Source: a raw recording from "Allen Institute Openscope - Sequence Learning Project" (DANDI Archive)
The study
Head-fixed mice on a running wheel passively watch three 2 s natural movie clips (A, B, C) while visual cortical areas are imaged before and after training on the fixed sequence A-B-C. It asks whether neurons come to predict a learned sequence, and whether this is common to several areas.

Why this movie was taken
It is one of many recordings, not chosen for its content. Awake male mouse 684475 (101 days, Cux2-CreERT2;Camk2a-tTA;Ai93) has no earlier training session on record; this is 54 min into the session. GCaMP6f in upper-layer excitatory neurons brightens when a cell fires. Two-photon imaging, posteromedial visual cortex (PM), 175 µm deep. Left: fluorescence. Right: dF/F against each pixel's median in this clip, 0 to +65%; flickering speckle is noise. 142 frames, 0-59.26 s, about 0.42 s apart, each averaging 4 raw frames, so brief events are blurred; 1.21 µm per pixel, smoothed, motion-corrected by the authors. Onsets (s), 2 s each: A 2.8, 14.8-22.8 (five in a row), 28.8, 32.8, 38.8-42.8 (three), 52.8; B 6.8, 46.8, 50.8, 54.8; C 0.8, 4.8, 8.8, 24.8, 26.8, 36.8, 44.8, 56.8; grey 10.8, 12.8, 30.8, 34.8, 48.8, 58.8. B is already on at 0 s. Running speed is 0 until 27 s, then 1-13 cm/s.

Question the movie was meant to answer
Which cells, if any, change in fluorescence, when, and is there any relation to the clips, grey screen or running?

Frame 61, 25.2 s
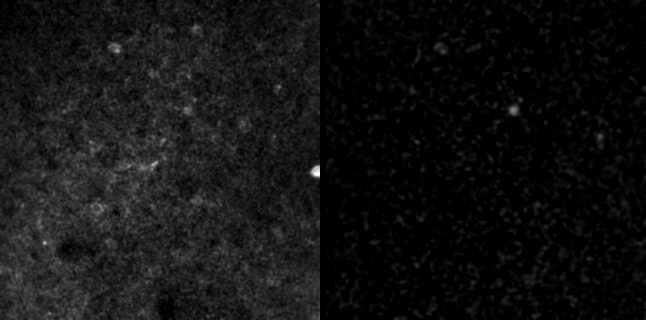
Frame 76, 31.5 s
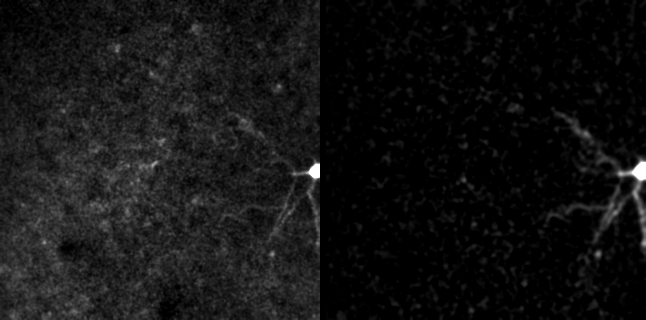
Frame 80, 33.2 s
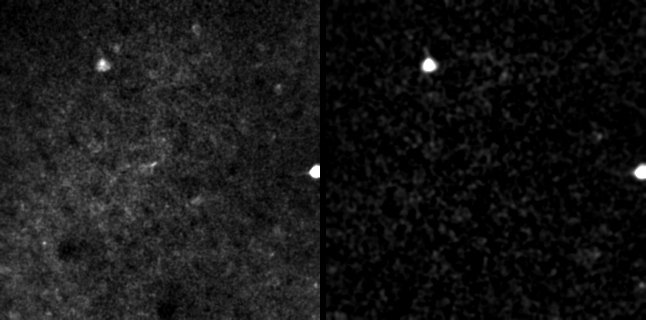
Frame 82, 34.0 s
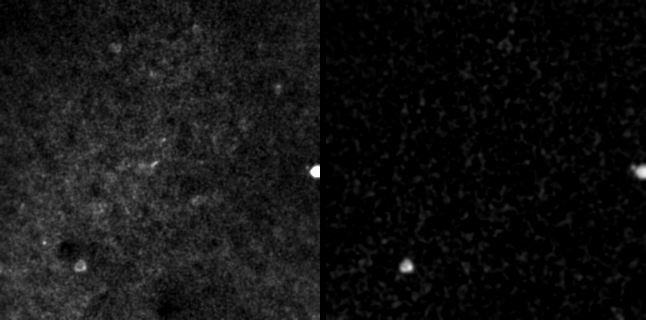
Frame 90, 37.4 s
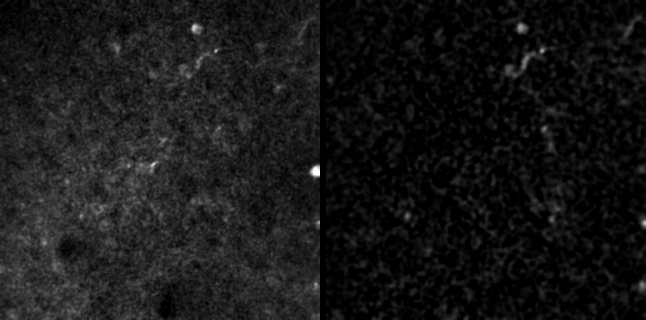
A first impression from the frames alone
The vessel-side A cell responds mainly when A was shown a few seconds earlier. In the notes this soma is raised in all six A showings directly preceded by A (starting 16.8, 18.8, 20.8, 22.8, 40.8 and 42.8 s; the last weakly). It is not reported, not evident or barely raised in A showings preceded by C, B or a longer grey (2.8, 14.8, 28.8, 38.8, 52.8 s). The clear exception, 33.6-34.5 s, followed grey, but A had ended only 2 s before. Ordinary tuning to a moment in A, or adaptation, would not predict this; recent-history facilitation in an untrained mouse would. It bears on the study's question because it would be sequence-context sensitivity before training. The pattern was found after inspection in twelve showings, and two of the absences rest on lack of report.

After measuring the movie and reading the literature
A clip-A neuron whose response size varies
One neuron beside a blood vessel in a mouse's visual cortex responded to all 12 showings of one film clip in a minute, more strongly when that clip had ended within the previous two seconds, but a week later, after sequence training, the same cell did not follow that rule in 7 showings.

The test that came out against the finding comes first. The same soma, found again seven days later, does not follow the rule (3 recent against 4 other showings, p = 0.80). The test that would decide, the full session before training with gaze, cannot be run from these movies.

The cell is real. A ring-shaped soma below a dark vessel brightens during clip A and at no other time in the minute, without motion, focus change or saturation. The first reader was right about which responses are large: all six A showings directly after A peak at 0.16-0.41 dF/F, and the largest (0.47) follows 2 s of grey after an earlier A. The reader was wrong that the cell is otherwise silent. The five remaining showings peak at 0.05-0.10 and exceed all 17 non-A windows. The cell responds to 12 of 12, with very variable size.

Does recent history set that size? With the rule as stated, A directly after A, it is not significant (p = 0.10-0.29). With the rule widened to 'A ended within two seconds', separation is perfect, 7 against 5 (p = 0.0013), and robust to ROI, neuropil and window; but the widening accommodates the exception. A graded model is borderline, and responses do not build steadily through the five-clip run.

A week later the ring is still an A cell, responding to 7 of 7 showings. The two largest responses follow a pair of C clips, which gave weak responses before; A-grey-A, formerly best, is among the weakest. Few showings and three training sessions in between mean that this argues against a stable property but does not exclude facilitation earlier.

Other cells are mixed. The 2 s rule appears in 0-1 of 33 clip-tuned ROIs. The directly-after-same-clip rule reaches p < 0.05 in 5 of 24, more than chance, but in 2 of 24 once the early part of the window is dropped. Two cells in the same movie hint at it.

I conclude that this is ordinary tuning to a moment in a natural clip with large variation in gain, most likely lined up with recent A by selection from one minute (68%); facilitation keeps 20%. What causes the variation is untested. Both ingredients are in print: variable gain of precisely timed movie responses (PMC8397750) and seconds-scale sensitisation in V1 layer 2/3 (PMC8873261). Neither requires sequence knowledge.

One lead remains. After training, the three largest A responses are the three that follow C (p = 1/35 on peaks, 0.057 on means; five of six other positions show nothing like it). It is a hypothesis only. No source paper was found.

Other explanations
1. Sensitising (facilitating) adaptation in this cell, about 20%. For: 7 of 7 recent showings above 5 of 5 others; lesser hints in (136,214) and (103,64); seconds-scale sensitisation is established in mouse V1 layer 2/3 (PMC8873261). Against: no steady build-up in the five-A run (0.08, 0.26, 0.41, 0.24, 0.18); not seen in the same cell a week later (p = 0.80, 3 against 4 showings, training between); 2 s rule in 0-1 of 33 other ROIs.

2. Shared arousal or population gain, about 5%. For: cell (103,64) correlates 0.45 with the target. Against: the other four correlate -0.16 to 0.15; pooled others 0.12; running -0.27. Pupil and gaze are not available, so cell-specific effects of eye position stay untested and belong to the best explanation.

3. Suppression by a preceding C, B or long grey, about 4%. For: 3 of 3 A-after-C are weak in session one. Against: 3 of 3 A-after-C are the largest in session two. One session cannot separate this from rival 1.

4. Artefact, under 1%. Motion, focus, vessel: excluded by a check and by the ring shape. Averaging of 4 raw frames: it blurs peaks, but frame phase does not correlate with size (0.06) and does not differ between groups (0.22 and 0.22 s). Tail of the previous showing: cannot explain 32.8 s, and separation survives starting the window at 0.6 s. Display scaling: the undone gamma does not clip this soma (maximum 1287 of 1619). Excerpting is the real weakness: one minute of a session of about an hour can throw up such an alignment, and this belongs to the best explanation.

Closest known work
Nearest, opened: PMC8873261 (passages read). Awake mouse V1 layer 2/3 pyramidal cells with GCaMP6f; many start with low gain and sensitise over seconds, as many as depress. Same: cell class, time scale, direction. Differs: V1, one continuous 10 s grating, no natural clips or interrupted repeats. Facilitation without training would therefore be a known kind.

Opened: PMC8397750 (passages read). Mouse V1 layer 2/3 responses to natural movies are brief episodes, precise in time, variable in gain across trials and weeks. Closest to my explanation. Differs: V1, GCaMP6s, and the passages read do not test the preceding clip.

Opened: PMC12803279 (passages read). Sequence context in V1; repeats are suppressed, the opposite direction.

Opened: PMC11906431 (passages read). Potentiation of V1 visual responses to repeated flashes within seconds; field potentials.

Not opened, abstracts only: PMC10849505 and PMC9981605, V1 sequence learning and expectation violation.

Left as new: only that the case would be in PM with natural clips, if real, which is not shown.

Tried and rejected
- Tail of the previous showing as the cause: rejected for the target. It may inflate the other-cell count: directly-after-same-clip ROIs with p < 0.05 fall from 5 of 24 to 2 of 24 when the window starts at 0.6 s.
- Running, time, frame phase: no relation.
- Shared gain: weak except for one cell at 0.45.
- Motion and focus: excluded.
- A looser ROI detector returned many noise ROIs for B with n = 4 and was discarded. The stricter one missed the target in both sessions, in the second it was dropped in favour of an off-centre position at (78,261), so it can miss cells with variable responses. Its ROIs share stimulus orders within a movie and are not independent. The target was measured directly.
- The p values printed as 0.000 in a check were a rounding fault in single precision; a check recomputes them as 0.018 and 0.048.

